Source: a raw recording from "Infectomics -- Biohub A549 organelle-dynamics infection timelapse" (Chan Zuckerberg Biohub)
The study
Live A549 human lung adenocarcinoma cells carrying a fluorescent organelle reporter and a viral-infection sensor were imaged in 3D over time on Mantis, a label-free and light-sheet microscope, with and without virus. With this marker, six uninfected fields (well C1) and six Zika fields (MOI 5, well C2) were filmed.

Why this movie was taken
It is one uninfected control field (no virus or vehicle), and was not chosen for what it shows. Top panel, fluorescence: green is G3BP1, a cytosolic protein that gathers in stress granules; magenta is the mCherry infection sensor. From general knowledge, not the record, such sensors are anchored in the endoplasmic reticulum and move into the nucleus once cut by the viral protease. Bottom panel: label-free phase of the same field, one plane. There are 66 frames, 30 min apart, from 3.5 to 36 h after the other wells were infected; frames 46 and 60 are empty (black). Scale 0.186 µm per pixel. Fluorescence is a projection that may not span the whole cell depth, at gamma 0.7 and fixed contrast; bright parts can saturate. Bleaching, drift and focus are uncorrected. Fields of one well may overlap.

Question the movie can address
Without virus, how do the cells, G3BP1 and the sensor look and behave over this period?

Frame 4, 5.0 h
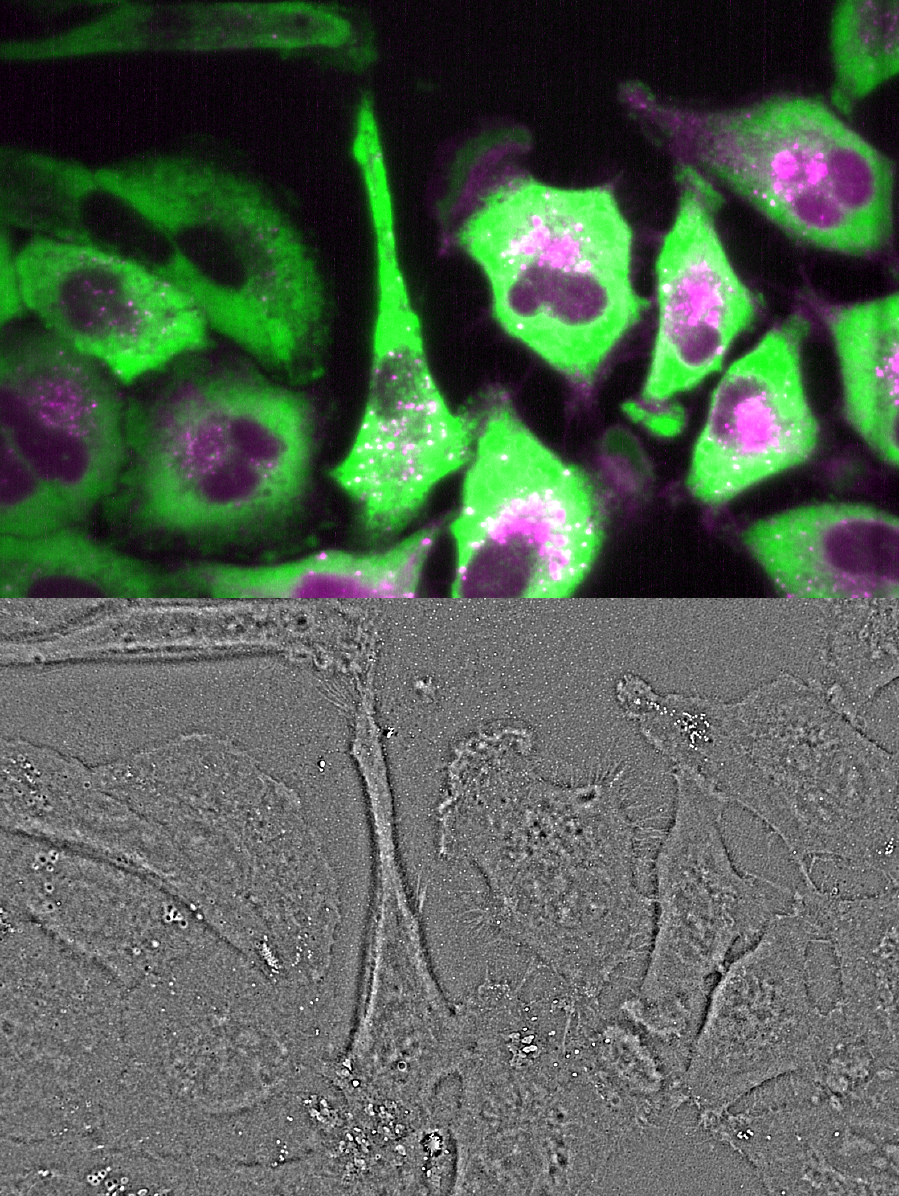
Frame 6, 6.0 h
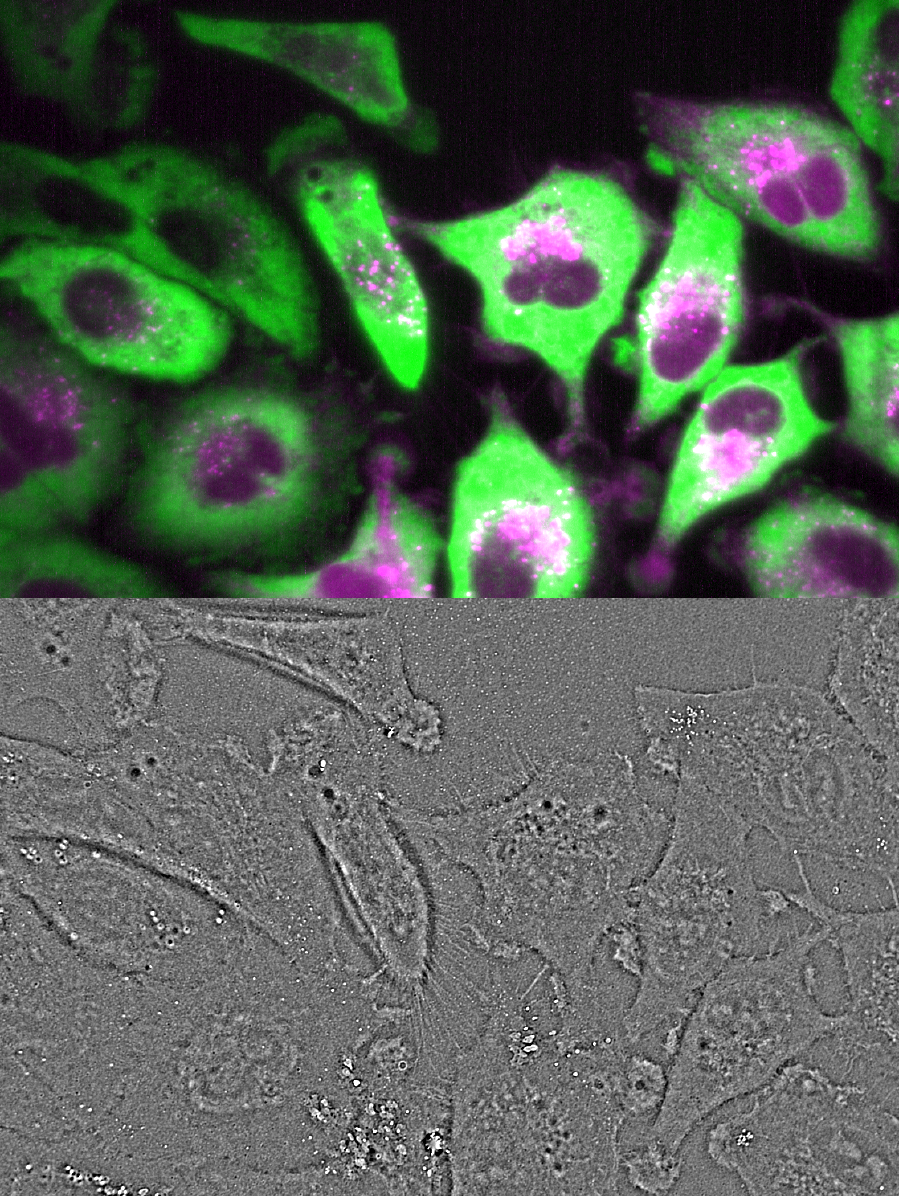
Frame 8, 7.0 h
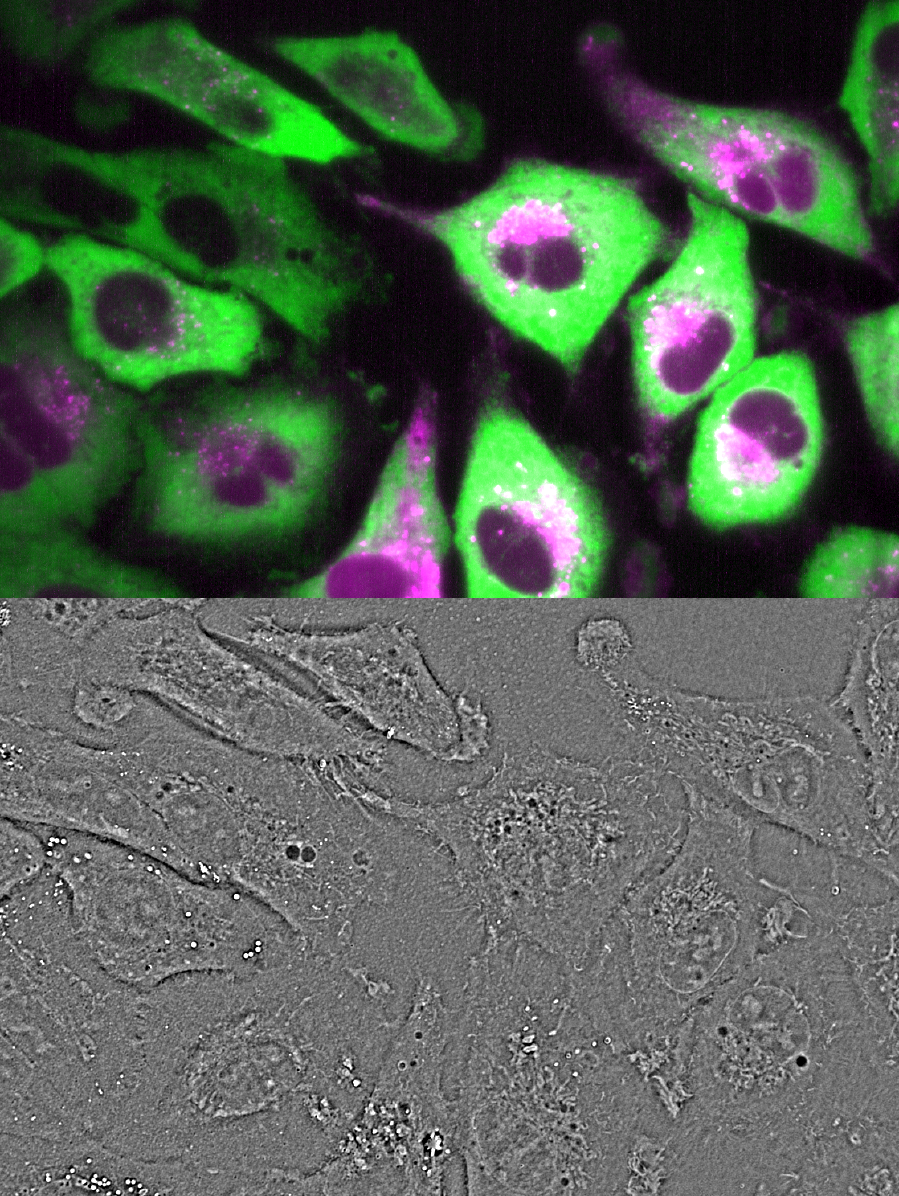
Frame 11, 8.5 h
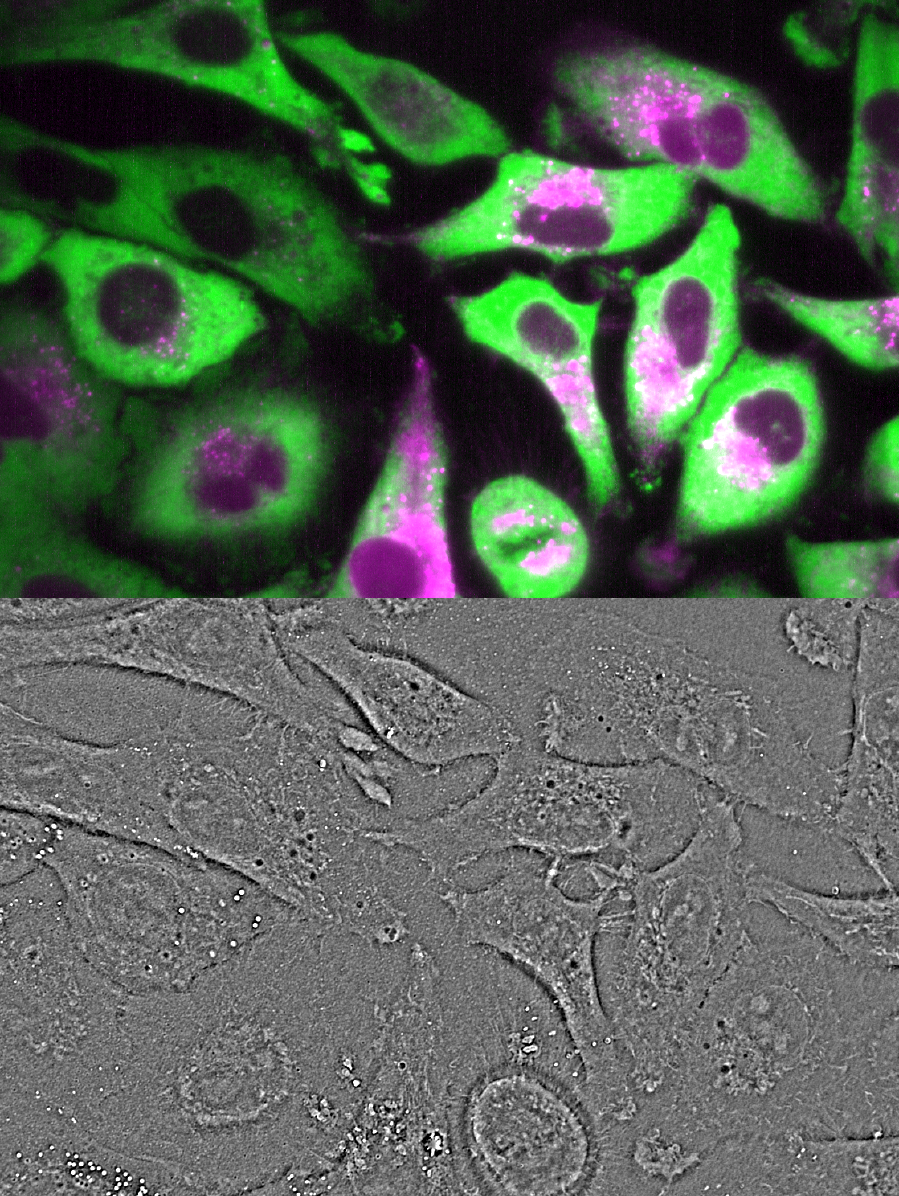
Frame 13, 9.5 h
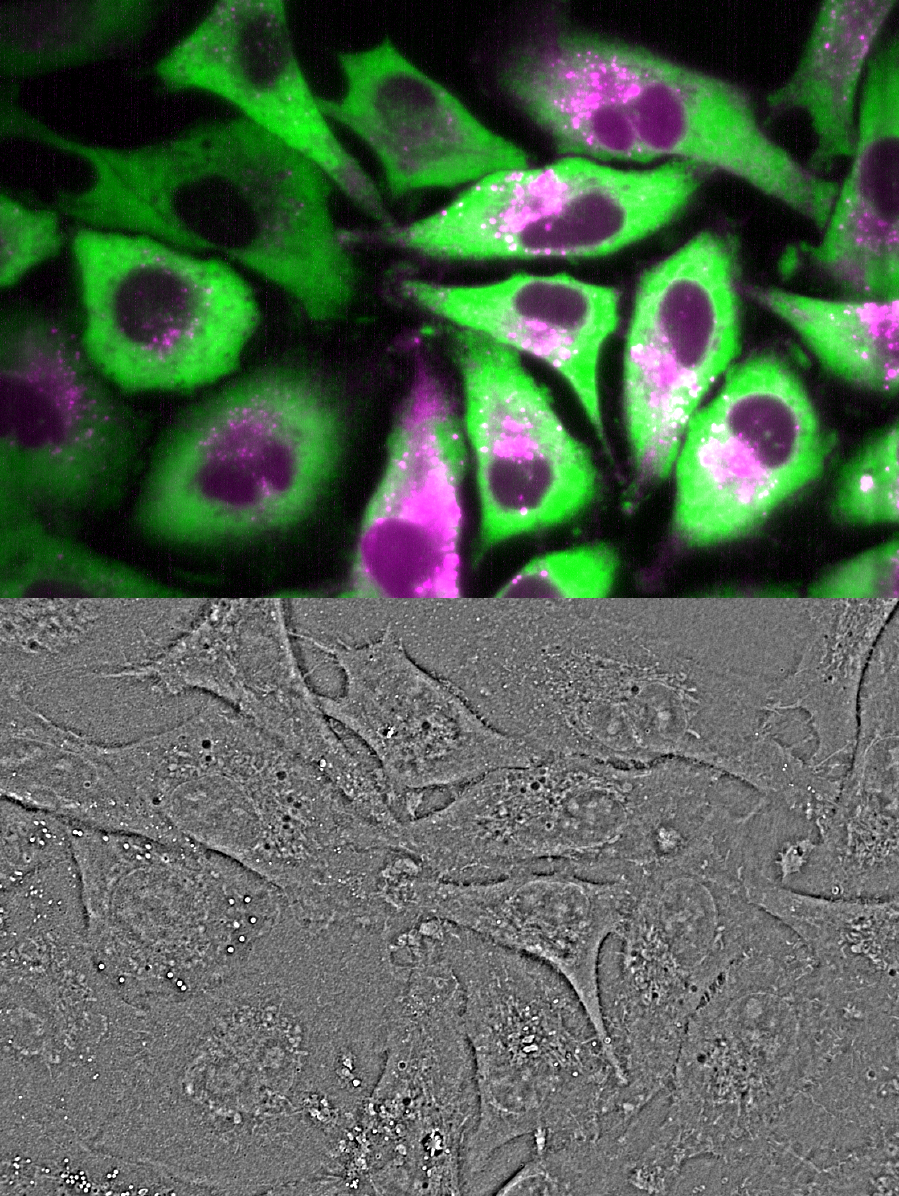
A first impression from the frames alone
The 'near-synchronous' mitoses at 29 h include two sisters, reaching metaphase together after about 24.5 h. The notes left the shared ancestry untraced. The sampled frames let the two daughters of the 4.5 h division be followed as neighbours: the upper becomes the oval right-centre cell and the lower the lower-right cell. Both are flat at 28.5 h, and at 29.0 h both show a G3BP1-free plate of similar orientation between two mCherry clusters. Both then divide by 29.5 h. The sisters therefore match to within about one frame over a whole cycle of roughly 24.5 h. Sister cells often have correlated cycle times, so the principle is known, but the precision is striking and this gives a true baseline cycle length for uninfected reporter cells. Common inheritance is the simplest reading; shared local conditions are an alternative. The other two cells in the burst were not traced.

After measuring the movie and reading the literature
Two sister cells divide together, as sisters often do
Two daughters of one uninfected lung-cancer cell, followed through nearly every frame, divided again in the same half-hour about 25 hours later, but this was one of only two pairs that could be compared in five films, and in the other pair the sisters missed each other by at least 4.5 hours.

What could not be tested comes first. The claim of striking precision needs sister differences compared with unrelated cells of the same age. In five uninfected fields only one witnessed sister pair completed both cycles, so that comparison cannot be made.

The observation itself is right. The mother rounds at 4.0 h and is two daughters at 4.5 h. Both can be followed to 28.5 h with no swap, and a backward nuclear track agrees. At 28.5 h both are flat, at 29.0 h both are in metaphase, at 29.5 h both have divided. Division to division is 25.0 h for each; sampling rounds any difference below half an hour to zero.

The meaning is modest. Of two witnessed pairs that can be judged, one matched. In the other, one sister was in metaphase at 31.5 h while its sister was still flat at 36 h, at least 4.5 h apart, checked in every usable frame to 32.5 h and again at the end. A third pair, in another field, is undecided. Two touching pairs presumed to be sisters divided 2.5 and 7.5 h apart. Cells of other mothers took 23.5, 24.0 and 25.5 h, so unrelated cells were nearly as well matched.

Sister similarity is established: in leukaemia cells the mean sister difference was 2.3 h with r = 0.85, in colon cancer cells r = 0.73. With an assumed spread of 3 h, a match within half an hour is expected in 18% of correlated and 9% of unrelated pairs. This match is about twofold evidence for inheritance; chance stays open and the mechanism is untested.

It is not a true baseline cycle length. The movie lasts 32.5 h, so only short cycles can be completed, and three cells in this field had not divided 25-28 h after birth. Published lineage work describes this censoring bias.

A shared local trigger is unlikely but weakly tested: two neighbours, 34 and 40 um from one sister, did not divide at 29 h.

One loose end: sister A's nucleus looked smaller and carried more sensor signal from about 26.5 h, with little change in B. Two neighbours also brightened, and a field-wide change after the empty frame could have produced part of it.

No paper accompanies the record. This is a correct trace of one ordinary sister pair, with nothing new in principle.

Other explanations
Coincidence among cells of similar cycle length: about 0.3. For: 1 of 2 pairs only; non-sister cycles agree within 2 h; two other cells rounded at 28.5-29.0 h. Against: only the literature prior.
Shared local conditions or neighbour signalling as trigger: about 0.05. For: the sisters stayed neighbours and others rounded then. Against: neighbours C and D, 40 and 34 um from A against 32 um for B, did not divide at 29 h; D did about 3 h later, C not by 36 h. Published work found proximity and spatial inhomogeneity do not explain such correlations. Two neighbours are not a strong test.
Cell swap: under 0.01.
'True baseline cycle length': not supported. The movie lasts 32.5 h, so only short cycles can be completed; three cells in the main field had not divided 25 h (two cells) and 28 h (one cell) after birth.
Projection, averaging or excerpting: cannot create the division events, which are also seen in the separate phase panel. The 30-min sampling rounds any difference under 0.5 h to zero; the focus shift after frame 46 and the projection may have produced the apparent sister difference in nuclear signal; the 32.5 h excerpt biases cycle length short and hides late sisters.

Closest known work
Nearest: PMC6303304 (opened at passages): leukaemia cells, cycle 19.7 +/- 2.6 h, sister difference 2.3 +/- 2.7 h, exponential, r = 0.85 against 0.25 for random pairs, 85 pairs. Same phenomenon; differs in cell type and number. An exponential of mean 2.3 h puts about 20% of pairs within 0.5 h (my arithmetic). Left as new: nothing beyond one more example in reporter A549 cells.
PMC6299096 (opened at passages): colon cancer cells, sister correlation 0.73, 80 pairs; sister fate similarity not explained by proximity.
PMC7018508 (opened at passages): neuroblastoma lineage trees; correlations not due to spatial inhomogeneity; shows the censoring bias that applies here.
PMC6039982 (opened at passages): A549 lineage tracking with yessotoxin; control doubling time 19 h, sister sub-trees similar; no control sister cycle-time correlation in the passages read.
PMC9822260 (abstract only): inherited factors and interdivision correlation patterns.

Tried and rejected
Sister-versus-unrelated statistic: cannot be run, n = 1 complete pair. Searched four other control fields for complete pairs, including a second look at other5 upper right and other2 top: none. Field overlap: no reliable overlap. Automatic nuclear track: good for position, too noisy for fine timing. other4 daughters were sampled, not followed in every frame, and neighbours there can be confused, so they carry no weight. Zika fields not opened; they cannot test an uninfected baseline. Plate orientation was not measured. The two other cells in the burst have no known birth time.

